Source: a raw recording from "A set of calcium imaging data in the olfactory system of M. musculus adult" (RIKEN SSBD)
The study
The dataset holds in vivo two-photon calcium recordings from the adult mouse olfactory system (sensory neuron cell bodies, their axon terminals in glomeruli, and mitral/tufted cells), comparing activity during nasal airflow and during odors at several dilutions.

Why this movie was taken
It is one recording of many, not chosen for what it shows, and may be uneventful. A living, tracheotomized mouse expresses the calcium sensor GCaMP3 in mitral/tufted cells; dendrites in glomeruli are inferred. Odor: benzaldehyde, 1:100 inferred from the file name. The final 7 may be a trial number (unsure). Artificial sniffing, one cycle per 0.6 s (inferred). Stimulus times are not recorded; odor onset near 55 s is inferred from signal timing in sampled trials of this series, and the end is unknown. Both panels show the same 509 x 509 µm field. Left: fluorescence (gray). Right: dF/F against the mean of 48-53 s (black no change, red to yellow to white increase, blue to cyan decrease), blurred by 4 µm. 88 frames, 0.429 s apart, 3-frame running mean, covering 39.9-77.3 s of an 81 s recording. No motion or bleaching correction; detector offset not subtracted. Single sniffs cannot be resolved; fast flicker or banding may be aliasing.

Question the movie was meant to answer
Does mitral/tufted cell calcium signal change around the time of the odor, and if so where, in which direction and for how long?

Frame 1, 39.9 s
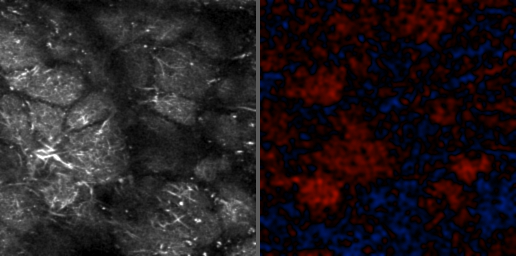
The rounded compartments packed across this field are probably olfactory bulb glomeruli, filled with the apical dendritic tufts of GCaMP3-expressing mitral and tufted cells. The fine bright threads are probably dendrites, and the dark seams between them fit unlabelled periglomerular cells, glia and vessels. In the mouse, sensory neurons expressing the same odorant receptor converge on a glomerulus and release glutamate onto these tufts. Calcium entering the dendrites brightens GCaMP3, while local interneurons restrain the output. Airflow alone can also drive sensory neurons, partly through their mechanical sensitivity, so sniffing can set a background rhythm. The experiment asks how benzaldehyde changes that activity.

About 15 s before the inferred odor onset, the network already appears unevenly active. Several glomeruli, most clearly a small one near the thick bright dendrites and its large neighbour, carry modestly more signal than they will at 48-53 s, while some surrounding regions carry slightly less. Because the increases follow glomerular outlines, uniform bleaching is an unlikely sole cause; airflow-driven or spontaneous activity that differs between glomeruli is plausible. Tissue drift could contribute, and one frame cannot separate these. No odor response can be claimed yet, and the later reference window may itself be a quieter phase.

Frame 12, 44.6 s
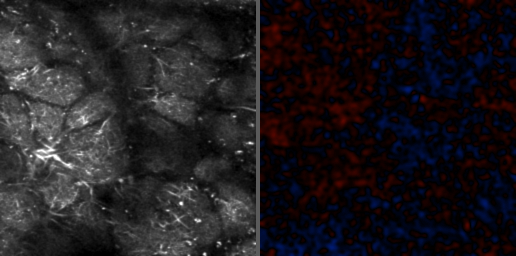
The raised calcium seen at 39.9 s was a brief episode. Most of the tufts that carried it, including the large glomerulus, fell to or just below their reference level within about a second, while the small glomerulus beside the thick dendrites stayed modestly raised until about 41.6 s. Such a fast, glomerulus-specific decline argues against bleaching or slow drift. It fits a short burst of mitral/tufted activity, airflow-driven or spontaneous, ending as the dendrites clear calcium and GCaMP3 releases it. The small glomerulus may have received longer sensory drive or weaker local inhibition, but this cannot be tested here.

The network then stays near the 48–53 s level, so that window does not look unusually quiet, as I had suggested; 39.9 s was the exception. The faint rise now spread over neighbouring glomeruli ignores their borders and is close to the flicker, so aliased sniffing or tissue movement could explain it. This is still well before the inferred odor onset.

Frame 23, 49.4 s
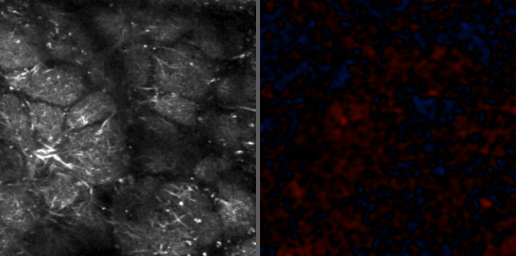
Mitral/tufted activity stays close to baseline, with no sustained or field-wide calcium change. Weak fluctuations follow glomeruli. At 45.5–46.3 s the large glomerulus across the dark seam from the thick dendrites dips by up to about 7%, while its smaller, brighter neighbour rises by about 4%. At 45.9 s the large one around the thick dendrites and a small dim one toward the right edge also rise by about 5–7%. The contrast fades by 46.8 s and is faintly reversed in the seam pair at 49.4 s. The oval glomerulus above the thick dendrites shifts from about 5% low at 46.8 s to 5–7% high at 48.9–49.4 s.

Separate glomeruli receive different receptor inputs, and local interneurons can inhibit neighbours, so mismatches could arise either way. Two of those rising at 45.9 s were also raised at 39.9 s, which suggests shared drive. In several glomeruli similar fluctuations recur at the same times in two other trials of this field, favouring input tied to the artificial sniffs, aliased by the slow scan, over spontaneous activity. The changes barely exceed the flicker, and frame averaging prolongs them. The latest frames also lie within the reference window, so their near-zero signal is partly built in. This gives a low, fluctuating baseline before the inferred odor onset.

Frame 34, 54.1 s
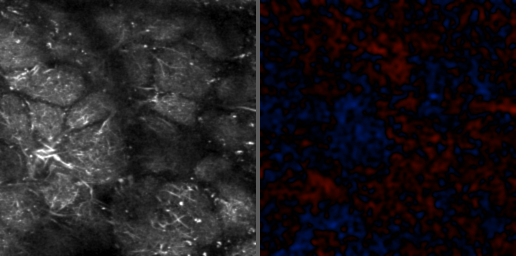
Mitral/tufted cells remain at baseline up to about a second before the inferred odor onset, with no glomerulus making a sustained change. The large glomerulus across the seam and its smaller, brighter neighbour briefly diverge again: the large one is slightly low at 51.1–52.4 s, while the neighbour turns slightly high by 51.9 s. By 53.2 s both are faintly raised, and this fades by 54.1 s. Rising together argues against steady reciprocal inhibition between the two; a recurring contrast at their border could reflect independent airflow-driven input or tissue repeatedly shifting in focus.

At 54.1 s the oval glomerulus and the large one around the thick dendrites dip slightly together, while the small glomerulus beneath these dendrites is slightly raised. Interneuron-mediated inhibition could lower several glomeruli at once, but the dip is shallow and crosses their shared border, so it may be sniff aliasing or movement. It should not be read as odor suppression unless it deepens and persists.

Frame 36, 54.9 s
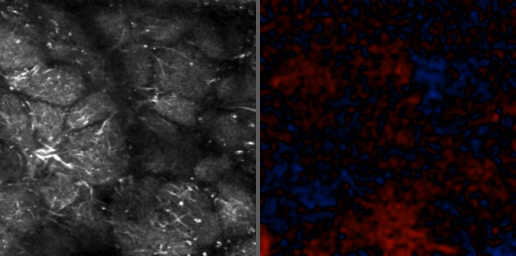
Mitral/tufted dendrites at the lower edge of the field may be starting to respond. By 54.9 s, calcium has risen by about 8% in the dim tissue beside the crossing dendrites, while the crossing-dendrite tuft itself stays within about 1% of baseline. The rise stops where the crossing dendrites begin, so a separate, dimmer glomerulus probably lies there. This is broader and more coherent than the recent flicker, and it falls at the inferred odor onset. Benzaldehyde-sensitive sensory neurons could be beginning to release glutamate there. The same tissue leads by a similar amount in one of two other trials, so a real early response is likelier than a stray episode. Frame averaging mixes in the next frame, so the true rise may start slightly later.

The small glomerulus beneath the thick dendrites turns slightly low, as does part of the large one across the seam. Lateral inhibition could do this, but both changes are weak. The shared dip at 54.1 s has largely faded, so it was not the start of odor suppression.

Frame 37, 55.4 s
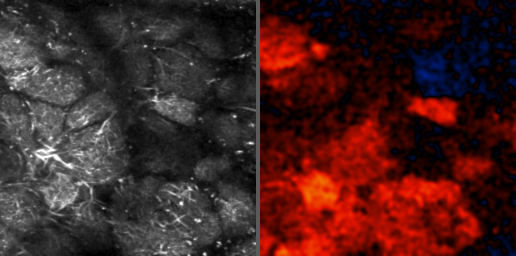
Mitral/tufted cells now respond strongly across many glomeruli, at the inferred odor onset. Within one frame interval, the small glomerulus beneath the thick dendrites goes from slightly low to the strongest rise in the field, about 43%, so its dip at 54.9 s was not lasting inhibition. Calcium also climbs by about 20% in the dim glomerulus at the lower edge, where I suspected a start, and now in its crossing-dendrite neighbour too. It rises similarly in the glomerulus around the thick dendrites, in the far upper-left one and in the small bright one across the seam. The oval glomerulus rises only weakly.

Several rises stop at glomerular borders, which argues against movement. The same map appears at this moment in two other trials of this field, so a timed stimulus rather than a spontaneous burst drives it. Benzaldehyde at this probably high dose likely activates many receptor types, whose sensory axons excite these tufts to different degrees. Part of the large glomerulus across the seam instead stays about 5% low, directly beside its rising neighbour. Interneurons driven by active glomeruli could be holding it back, or its own sensory input may arrive later. This lag is shallow, but it too recurs in the other trials.

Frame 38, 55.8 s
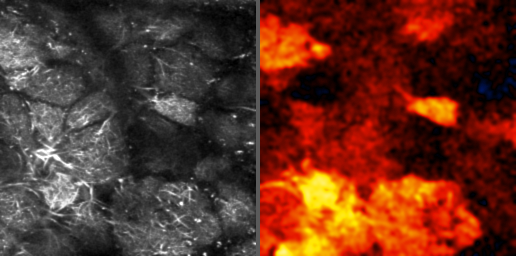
Mitral/tufted cells are separating into strong and weak responders. Calcium climbs further in the small glomerulus beneath the thick dendrites, now visibly brighter in raw fluorescence, and in the crossing-dendrite, far upper-left and small bright glomeruli. A glomerulus at the top edge, barely active before, joins them. Stronger or longer sensory glutamate release probably drives these tufts, though frame averaging would stretch even a step-like onset into a ramp. A thin process entering the small bright glomerulus also begins to rise, possibly a dendrite of the cells feeding its tuft.

The low signal beside that glomerulus has not held: the large one across the seam rises slightly above baseline, so its dip was transient at most. Meanwhile the rounded glomerulus just below the upper-left responder loses its initial rise of about 10% and returns to baseline, while its lower neighbour rises up to their shared border. Interneuron inhibition may be cutting short its weak input, or that input may itself be failing. The glomerulus around the thick dendrites stays modestly raised, not climbing with the strong responders.

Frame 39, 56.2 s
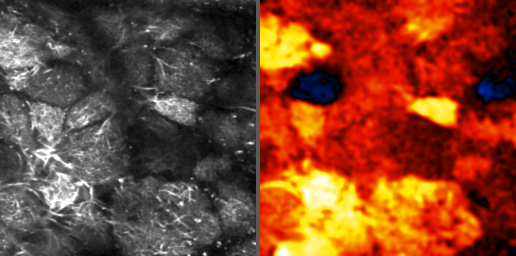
Mitral/tufted cells now begin to respond in both directions. Calcium keeps climbing in the strong responders, with the small glomerulus beneath the thick dendrites near +130%, and the lower neighbour of the rounded glomerulus joins them more clearly. The rounded glomerulus itself crosses below baseline through its core, by only a few percent so far, and one near the right edge falls about as far. Both decline while surrounding tissue rises, so movement or bleaching alone is unlikely. The same two glomeruli fall in two other trials of this field, so this is probably the start of real suppression.

Active glomeruli may recruit interneurons that inhibit these tufts. Alternatively, benzaldehyde may reduce their airflow-driven sensory input. In other mice, odors can inhibit sensory neurons (PMC7335155), and suppressed mitral/tufted calcium nearly always came with reduced glutamate signal in the same glomerulus (PMC8059884), which favours lost input. Mitral/tufted calcium alone cannot separate the two.

A weaker rise now spreads across most other glomeruli and the seam, including the large glomerulus that dipped earlier. Broad weak excitation at this dose could cause it, as could out-of-focus dendrites, whose light would partly mask suppression.

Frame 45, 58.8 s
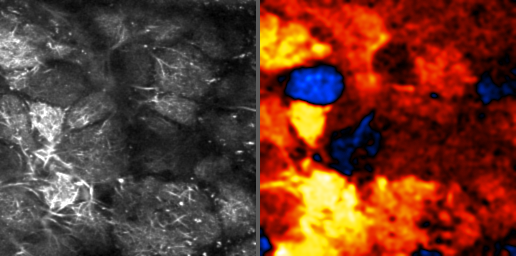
Mitral/tufted cells now separate by duration as well as direction. The small bright glomerulus across the seam peaks near +93% at 56.2 s, starts falling after 56.7 s and is down to about +17% by 58.8 s; the top-edge responder fades similarly. The small glomerulus beneath the thick dendrites holds most of its calcium, the far upper-left one loses about a third, and the rounded glomerulus's lower neighbour climbs to nearly +100%. Because these persist, odor ending alone is an unlikely cause of the decline. Sensory adaptation, or inhibition of sensory terminals or tufts, could be cutting the transient responses short.

Suppression in the rounded glomerulus reaches about -18% by 57.1 s and -22% by 58.8 s, supporting sustained inhibition or loss of airflow-driven drive. The glomerulus around the thick dendrites loses its early rise and sits at baseline from about 57.5 s, with only patchy, shallow lows, as slower inhibition or adaptation offsets its excitation. As the broad weak rise ebbs, a dim, narrow glomerulus above the seam's small bright one also returns near baseline, so out-of-focus signal may have masked some suppression earlier.

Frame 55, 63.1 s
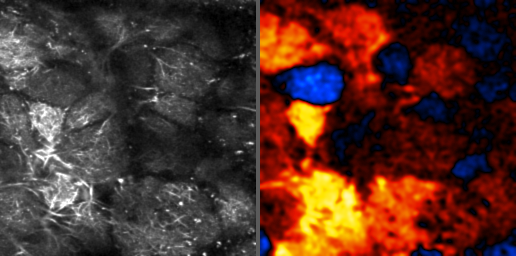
Mitral/tufted cells settle into a sustained, glomerulus-specific pattern about eight seconds after the inferred odor onset. Calcium stays high in the glomerulus beneath the thick dendrites and in the rounded glomerulus's lower neighbour, at roughly +85%, while the far upper-left one slowly declines. The rounded one stays strongly suppressed. Continued benzaldehyde drive and inhibition probably maintain this, though the odor's end is unknown.

As the broad weak rise ebbs, more suppression appears. The dim, narrow glomerulus above the seam's small bright one falls a few percent below baseline from about 60.1 s, as does another small dim one near the right edge, to about -7%. This fits the masking idea, but delayed inhibition could add to it.

Across the seam, the large glomerulus that first dipped had climbed to about +40%. It is now fading, from about +35% at 59.7 s to +15% at 63.1 s, so it was excited late rather than inhibited. Its small bright neighbour, excited early, is back at baseline from about 61.4 s and merely flickers around it. Different sensory input and local inhibition could stagger their timing. The glomerulus around the thick dendrites stays within a few percent of baseline, which weakens my suggestion that slower inhibition was overtaking its excitation.

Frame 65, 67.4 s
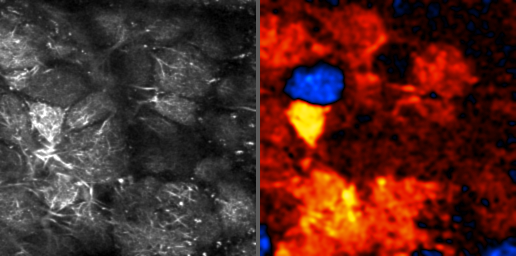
Mitral/tufted cells hold the sustained pattern until about 66.9 s, then much of it unwinds within a frame or two, probably because odor drive is ending. By 67.4 s, calcium falls from about +80% to below +50% in the glomerulus beneath the thick dendrites, and the far upper-left one continues down. The small bright glomerulus across the seam goes from baseline to about +17%, the dim, narrow one above it nears baseline, and the small dim one near the right edge loses its suppression, visibly brightening in raw fluorescence. A brighter glomerulus below that one, weakly raised throughout the odor, also climbs. Opposite changes in separate glomeruli argue against movement or bleaching alone, and the same switch comes at this moment in two other trials, as a timed odor end would produce. Release from inhibition, or returning airflow-driven input, could produce these recoveries. A weak field-wide rise contributes too.

The offset is incomplete: the rounded glomerulus stays suppressed and its lower neighbour strongly active. Lingering odor, or high receptor sensitivity, could sustain both, so the odor's end remains a guess.

The large glomerulus across the seam, still above baseline, bumps up at 64.0 s, ebbs by 66.6 s and rises again, probably fluctuating on its decline before the offset lifts it.

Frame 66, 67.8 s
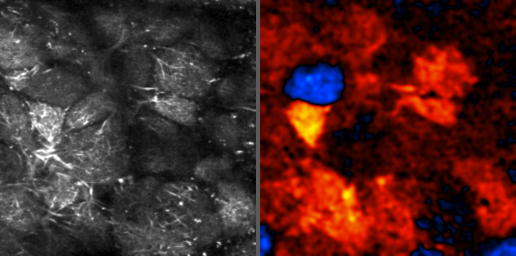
Mitral/tufted cells continue their offset response, and some suppressed tufts now overshoot baseline. The small dim glomerulus near the right edge that had just lost its suppression reaches about +18%, and the dim, narrow one across the seam also moves above baseline. The brighter glomerulus below the right-edge one stays near +23%, but it was never suppressed, so its rise is not a rebound. Calcium climbs further in the small bright glomerulus across the seam. The thin process entering it rises too, but it had stayed raised while that tuft sat at baseline, so they need not share cells. Release from inhibition with brief rebound firing, or returning airflow-driven sensory input, could produce the overshoots. The large glomerulus rises alongside, so one is not simply inhibiting the other here.

The excited group decays instead: calcium falls in the glomerulus beneath the thick dendrites and the far upper-left one, and the crossing-dendrite tuft returns to baseline while the dim glomerulus beside it stays raised. As the field-wide rise also ebbs, it cannot explain the overshoots. The rounded glomerulus stays suppressed, while its lower neighbour weakens by about a quarter. Fading benzaldehyde drive fits best, though frame averaging blurs the order and the odor's end is unrecorded.

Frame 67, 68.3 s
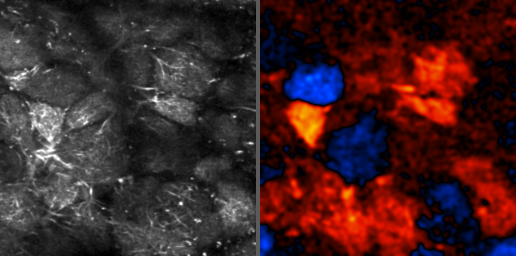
Mitral/tufted cells move from losing excitation to falling below baseline in some glomeruli. The tuft around the thick dendrites, near baseline with only patchy lows at 67.8 s, is now shallowly suppressed, by about 8%, across almost its whole outline. The far upper-left glomerulus, excited through the odor response, crosses from raised to about baseline or just below, and the crossing-dendrite tuft turns slightly low while the dim glomerulus beside it stays raised.

Such undershoot could come from inhibition outlasting the fading odor drive, from intrinsic after-hyperpolarization, or from adapted sensory neurons giving less airflow drive than before. The ebbing field-wide rise may also unmask it, but does not explain why it respects glomerular borders. Nor does bleaching, since the same abrupt drop comes at this moment in two other trials.

The recovered glomeruli do not follow: the seam pair and those near the right edge stay active, so any inhibition is local. The rounded glomerulus remains strongly suppressed, while its lower neighbour and the glomerulus beneath the thick dendrites keep decaying. The new drops need to persist to count as lasting suppression.

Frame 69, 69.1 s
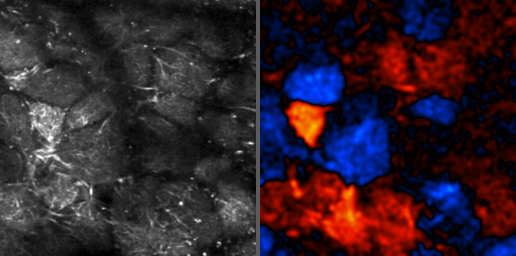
Most mitral/tufted cells end their brief offset activity, and in several glomeruli calcium now drops below baseline. The small bright glomerulus across the seam nears baseline by 68.7 s and is about 14% below it at 69.1 s, visibly dimmer in raw fluorescence. Its large neighbour weakens but stays raised, and the two near the right edge fade, so the fall has now reached the recovered glomeruli too. A short rebound or burst of airflow-driven input, then renewed inhibition or lost sensory drive, would fit. The dim, narrow glomerulus beside the large one does the opposite. Slightly suppressed during the odor, it has climbed steadily since 67.4 s to about +20%, a slower overshoot than its neighbours show.

Suppression around the thick dendrites deepens to about -18% across its outline, so it was not momentary flicker. The top-edge glomerulus, an early transient responder, also falls low. The ebbing field-wide signal contributes, but the sharp glomerular borders argue for more than that.

The thin process beside the small bright tuft remains raised as the tuft falls, so it probably belongs to other cells. The rounded glomerulus stays suppressed and its lower neighbour active, so the offset remains uneven.

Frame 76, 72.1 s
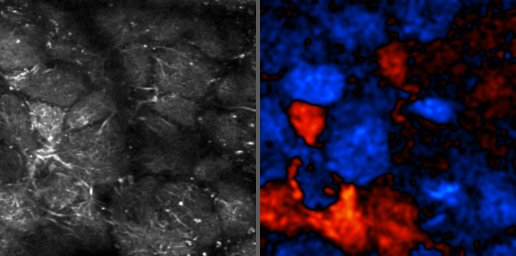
Mitral/tufted cells continue winding down unevenly, with excitation ending in some glomeruli and lingering in others. The small glomerulus beneath the thick dendrites, once the strongest responder, loses its remaining rise and is slightly low by 71.7–72.1 s, while threads beside it stay raised, so they probably belong to other cells. The glomerulus near the lower right edge that was active at offset also falls, to about -15%, again dimming in raw fluorescence. Its offset activity was therefore brief, like that of the small bright glomerulus across the seam, which stays suppressed.

The rounded glomerulus's lower neighbour declines gradually, from about +50% at 69.1 s to +27%, but remains active. This is probably slower than GCaMP3 decay alone, suggesting waning residual drive. The dim tissue between the small glomerulus and the crossing dendrites stays strongly raised, near +35%. The dim glomerulus touching the crossing dendrites is modestly raised, but the crossing-dendrite tuft itself is low. The large glomerulus across the seam approaches baseline, while its narrow neighbour peaks near 70.4 s and decays later.

Suppression persists in the rounded glomerulus and around the thick dendrites. Two dim upper glomeruli, including the early top-edge responder, and one at the far left also fall to about -10 to -14%. These drops recur in two other trials, so they are probably undershoot after excitation rather than bleaching or drift.

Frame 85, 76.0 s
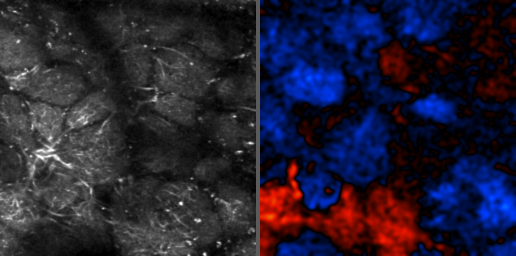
Mitral/tufted cells in the rounded glomerulus's lower neighbour lose the last of their long excitation. Calcium declines gradually, from about +25% at 72.6 s through +14% at 73.4 s to near baseline by 76.0 s, without a sharp end. Residual benzaldehyde drive probably wanes over many seconds, since calcium clearance and GCaMP3 decay alone should be faster. The rounded glomerulus stays suppressed, only slightly less deeply, so ongoing excitation of this neighbour is not needed to hold it down; other inhibition or lost airflow-driven input is more likely.

The glomerulus beneath the thick dendrites, once the strongest responder, sinks to about -12% from 73 s onward, fitting inhibition or weaker sensory drive after the odor. Suppression around the thick dendrites eases by 76.0 s but deepens near the lower right edge, so recovery is not synchronized.

Along the lower edge, the strongest patch weakens from about +34% to +16%, and the dim glomerulus beside the crossing dendrites stays raised. The lower-left glomerulus, which had declined through the odor, has instead brightened slowly since the offset, from about +11% to +21%. The same slow rise occurs in two other trials, each from a restored baseline, so a delayed increase in sensory drive or release from inhibition explains it better than focus drift.

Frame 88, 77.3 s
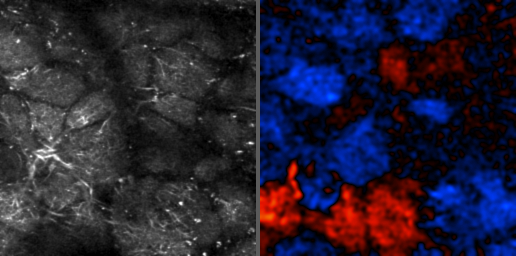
Mitral/tufted cells in the dim glomerulus beside the crossing dendrites become slightly more active at the very end, from about +12% at 76.4 s to +18% at 77.3 s. The rise fills this glomerulus to its sharp border and stops there. The crossing-dendrite tuft beyond that border does not join in and stays about 9% low. Small ups and downs of this size have occurred here for several seconds and fall at nearly the same times in two other trials of this field. Sensory input tied to the artificial sniffs, aliased by the slow scan, is therefore more likely than renewed spontaneous activity or focus drift, and one frame cannot show a lasting increase.

The large glomerulus across the seam also rises faintly, beside its still-raised narrow neighbour, and the oval one turns slightly high; both are within flicker. The lower-left glomerulus stays near +21%. The rounded glomerulus remains about 20% low and the one around the thick dendrites about 13% low, so the latter's easing at 76.0 s did not continue.

About 22 s after the inferred odor onset, the network has not returned to its reference state. Lasting inhibition or reduced sensory drive probably contributes. Bleaching explains little of it, because the other trials start from nearly the same fluorescence and fall to the same levels again.

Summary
In each glomerulus, olfactory sensory axons excite mitral/tufted dendrites while local interneurons restrain them; GCaMP3 reports the resulting calcium. After a brief glomerulus-specific episode at 39.9 s, activity stayed near baseline until about 54.9 s, when a modest rise began in a dim glomerulus at the lower edge. By 55.4 s many glomeruli were excited, most strongly the small one beneath the thick dendrites, which peaked near +130%. The rounded glomerulus dipped below baseline at 56.2 s, reached about -20% within three seconds and stayed there to the end. Its lower neighbour climbed to about +100%, then decayed gradually from 67 s to baseline by 76 s. The small bright glomerulus across the seam responded for about five seconds. Around 66.9–67.8 s, probably as odor drive ended, excited tufts decayed while some suppressed ones recovered or overshot. By 69–72 s many fell below baseline. At 77.3 s the lower-left glomerulus and the dim one beside the crossing dendrites were still raised, while the crossing-dendrite tuft itself was low. Two other trials of this field repeat this sequence closely, so benzaldehyde probably sets excitation and inhibition, or loss of input, separately for each glomerulus.

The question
Yes, for whether, where and in which direction; partly for how long. Mitral/tufted calcium changes near the inferred odor onset in both directions and by glomerulus, at the same times in three trials. Excitation appears at 54.9–55.4 s and is strong by 56.2 s beneath the thick dendrites, in the far upper-left glomerulus and in the rounded one's lower neighbour. It lasts from about 5 s to about 20 s, and to the end of the movie along part of the lower edge. Suppression of the rounded glomerulus lasts from 56.2 s to at least 77.3 s. The one around the thick dendrites is near baseline through the odor and suppressed across its outline from 68.3 s. Lateral drift is under half a micrometre, and fluorescence in the rounded glomerulus is nearly restored at the start of the other trials, so drift and bleaching explain little. Unrecorded odor times and the lack of a blank trial leave causation and the true offset open.

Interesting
1. The rounded glomerulus and the one around the thick dendrites were raised at 39.9 s and later suppressed. Suppression may reveal tonic, airflow-driven activity. A similar, weaker pattern appears at 39.9 s in the two other trials, so it may be tied to the protocol rather than spontaneous. The strongest responder was also raised then, so confidence is low to moderate. In other mice, suppressed mitral/tufted calcium nearly always came with reduced glutamate signal in the same glomerulus (PMC8059884), which favours lost input. Varying or stopping airflow, while imaging sensory terminals in the same glomeruli, would test this.

2. Near 67 s, some suppressed tufts overshot as excited ones decayed, and a dim, narrow glomerulus across the seam overshot more slowly, peaking near 70 s. This could be rebound after inhibition or returning sensory drive. The opposite changes are clear and repeat across trials; their cause is unknown. Recorded odor offset and local GABA-receptor blockade could separate these.

3. The lower-left glomerulus brightened slowly after the odor, from about +11% to +21%, in all three trials. Delayed release from inhibition or lingering odor could cause it. Confidence that it is real is fairly high; its cause is open. Longer recordings with blank trials and sensory-terminal imaging would test this.

